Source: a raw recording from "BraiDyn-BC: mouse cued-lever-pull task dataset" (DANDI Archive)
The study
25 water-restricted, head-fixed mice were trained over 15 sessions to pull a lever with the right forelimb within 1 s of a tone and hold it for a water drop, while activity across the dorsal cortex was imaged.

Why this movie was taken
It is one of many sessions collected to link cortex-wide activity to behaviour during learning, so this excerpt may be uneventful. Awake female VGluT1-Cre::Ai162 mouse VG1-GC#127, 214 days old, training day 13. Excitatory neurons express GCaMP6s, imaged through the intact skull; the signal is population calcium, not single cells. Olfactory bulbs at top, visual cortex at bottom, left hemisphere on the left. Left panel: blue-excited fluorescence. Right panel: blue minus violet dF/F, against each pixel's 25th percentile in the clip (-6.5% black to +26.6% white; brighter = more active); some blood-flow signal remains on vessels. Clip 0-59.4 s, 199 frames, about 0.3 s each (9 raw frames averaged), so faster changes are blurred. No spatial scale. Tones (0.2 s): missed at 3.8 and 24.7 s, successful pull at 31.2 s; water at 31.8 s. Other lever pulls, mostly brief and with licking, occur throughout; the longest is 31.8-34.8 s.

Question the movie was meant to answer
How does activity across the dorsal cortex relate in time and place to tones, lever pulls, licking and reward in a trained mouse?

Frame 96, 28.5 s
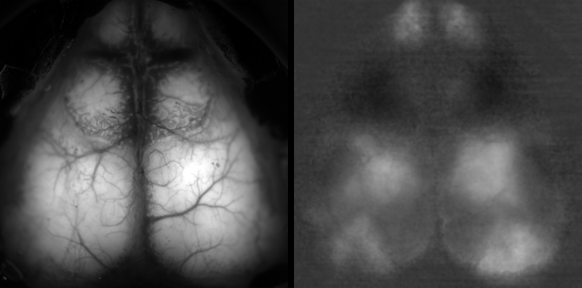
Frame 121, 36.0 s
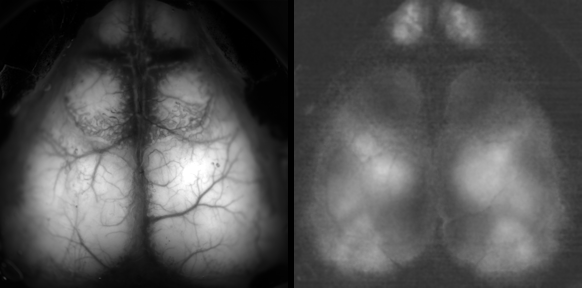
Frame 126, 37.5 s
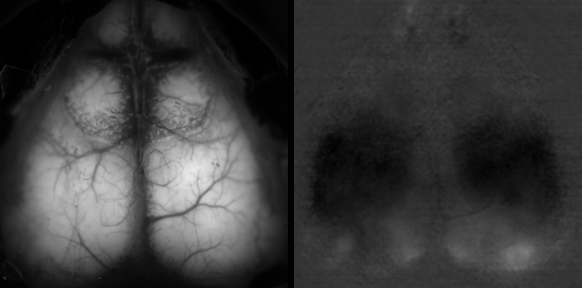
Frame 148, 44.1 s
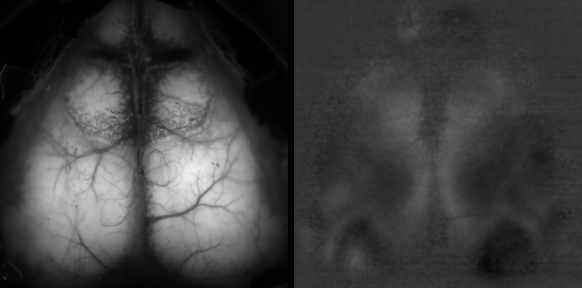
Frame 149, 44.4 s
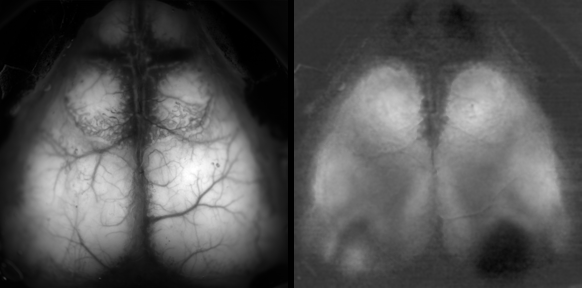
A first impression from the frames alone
The left limb area contains two nodes, and the posteromedial one dominates the lever hold. Seen: in several frames (1.5, 3.3, 21.0, 36.0, 45.6, 55.8 s) the left limb signal resolves into a small anterolateral spot and a larger posteromedial one. At 33.9 s, during the hold, the larger posteromedial spot stands out alone; after release, at 36.0 s, both are bright. Known: in mouse somatosensory maps the hindlimb area lies posteromedial to the forelimb area. Inference: the focus read in the notes as right-forelimb drive or feedback might include hindlimb or trunk, so bracing posture could dominate the hold. The bright right partner fits a two-sided postural component.

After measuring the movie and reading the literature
Two limb spots; the rear one outlasts
In one mouse, the left limb area of cortex splits into two spots, and in 5 of 5 long lever holds the rear, inner spot (probably hindlimb or trunk) ended brighter than the outer, front one (probably forelimb); a second mouse did not show this, and the rear spot also lights up without a pull.

First, what is missing: there is no paw map, atlas registration, hindlimb video or violet-only trace in these movies, and this mouse's long holds always overlap with licking. The body-part names and the cause are therefore inferred.

The mouse pulls with its right forepaw, so the left limb cortex should respond. Two spots are there. They recur together in 6 of 8 tested frames and ICA separates them. A vessel crosses the gap, but the dip does not follow its darkness. They are not independent: they correlate at 0.91 and one mode holds 91% of local variance. The pair is visible in 4 of 5 other movies and unclear in the fifth.

Their positions relative to each other and to barrel cortex fit forelimb and hindlimb cortex, using published coordinates. That is inference.

During the 31.8-34.8 s hold both begin near 14%. The outer spot falls to about 9% and the inner one climbs to about 22%. It stands out partly because its neighbour fades. In this mouse the inner spot ends brighter in 5 of 5 long holds over three sessions, with shifts of +4.8 to +9.3 points, at the 92nd-99th percentile of equal windows. The outer spot falls in all five; the inner one rises in only three. On the right, the inner spot ends brighter in 2 of 5. Mouse 85 gives no clear case in 4 holds. Short pulls show no such dominance. The claim is therefore about one mouse's left hemisphere.

It is not specific to holding. At 23-24 s the inner spot is bright with no lever or lick contact for over two seconds. In mouse 85, one stretch of held lever without licks leaves both spots dark, and one of licking without lever drives both. Both spots follow whole-body load in 4 of 4 task clips, but the difference between them does so beyond chance in only 1 of 4. Bracing posture thus remains possible, not shown; forelimb adaptation is about equally likely.

The averaging and baseline cannot produce opposite trends in one hold, though slow blood-flow residue is not excluded.

Nearest in print is LocaNMF, which already separates upper- and lower-limb components during a lever-grab task. The source passages read do not contrast the two areas during a hold. What is left as new is a within-hold shift in one mouse. The released atlas transforms and load traces, restricted to long holds without licking, would test it across animals.

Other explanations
1. Forelimb adaptation alone: A fades as the paw stops moving, P merely persists. 0.35. For: A falls in 5 of 5 holds while P rises in only 3. Outside holds the nodes share a best lag of 0 frames, so P is not simply a delayed copy.
2. P is itself forelimb cortex and A a more lateral limb or face zone: 0.15. No paw map exists; position relative to barrel and the two-sided component argue against.
3. Reward or licking sustains P: 0.1. Lever and lick correlate at 0.79-0.95 in this mouse, so its holds cannot separate them. Against: P bright at 23.1-24.0 s with neither.
4. Slow blood-flow residue over the seconds of a hold: 0.1. The correction is a plain subtraction and sinus signal remains visible. Against: P is focal and rises within 0.6-1.2 s. Not tested with violet alone.
5. One area split by a vessel: 0.05. Dip does not track vessel darkness; time courses diverge in the hold.

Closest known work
NEAREST: PMC7179949 (LocaNMF; opened, keyword passages). Same - widefield mouse imaging with lever grabs, separate upper- and lower-limb somatosensory components, bilateral upper-limb activity at lever grab. Left as new - only the late lower-limb-side dominance in long holds, seen in one mouse.
PMC10097678 (opened, keyword passages): same - widefield imaging while a forelimb holds a manipulandum; fS1 and hS1 coordinates. Differs - passive displacement; silencing hS1 did not impair performance.
PMC9833054 (opened, keyword passages): same - hindlimb and forelimb ROIs measured separately in water reaching, widespread bilateral activity. Differs - reaching, not holding.
PMC9671502 (opened, keyword passages): same - lever pulls, somatosensory-limb cortex most informative. Differs - before the pull, limb areas pooled for decoding.
PMC12307678 (source, opened): same data, no such contrast found.
PMC13485463 (opened; no match for hindlimb or posture words): forepaw force fMRI.

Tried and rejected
One area plus vessel: unlikely.
Lag between nodes: best lag 0 frames in 4 of 4 task clips outside holds, left and right.
Load as cause of P-A: weak, beyond the shift null in 1 of 4 clips.
Hold specificity: not supported.
SVD contrast between A and P: not found in mode 2.
Clean one-sided A and two-sided P in every movie: not found. A has a partner in rec_16130827, and the left P component in mouse 85 is one-sided.
Short pulls: no P dominance. Means peak at P 8.5, A 8.2 here, and A exceeds P in the two other sessions.
Mouse 85 P ROI was misplaced in a check and corrected in a check.
Resting mouse 87: single-ROI load correlation P 0.58, A 0.40.

PROCESSING CHECK: 9-frame averaging cannot make two fixed spots but hides order below 0.3 s. The per-pixel baseline offsets levels (P>A) but not shifts within a hold. Dim-pixel damping could scale A down, yet cannot make A fall while P rises, as in the main hold. Scatter through the skull blends the spots. Each session is one 60 s excerpt, so 3 sessions give only 5 holds.

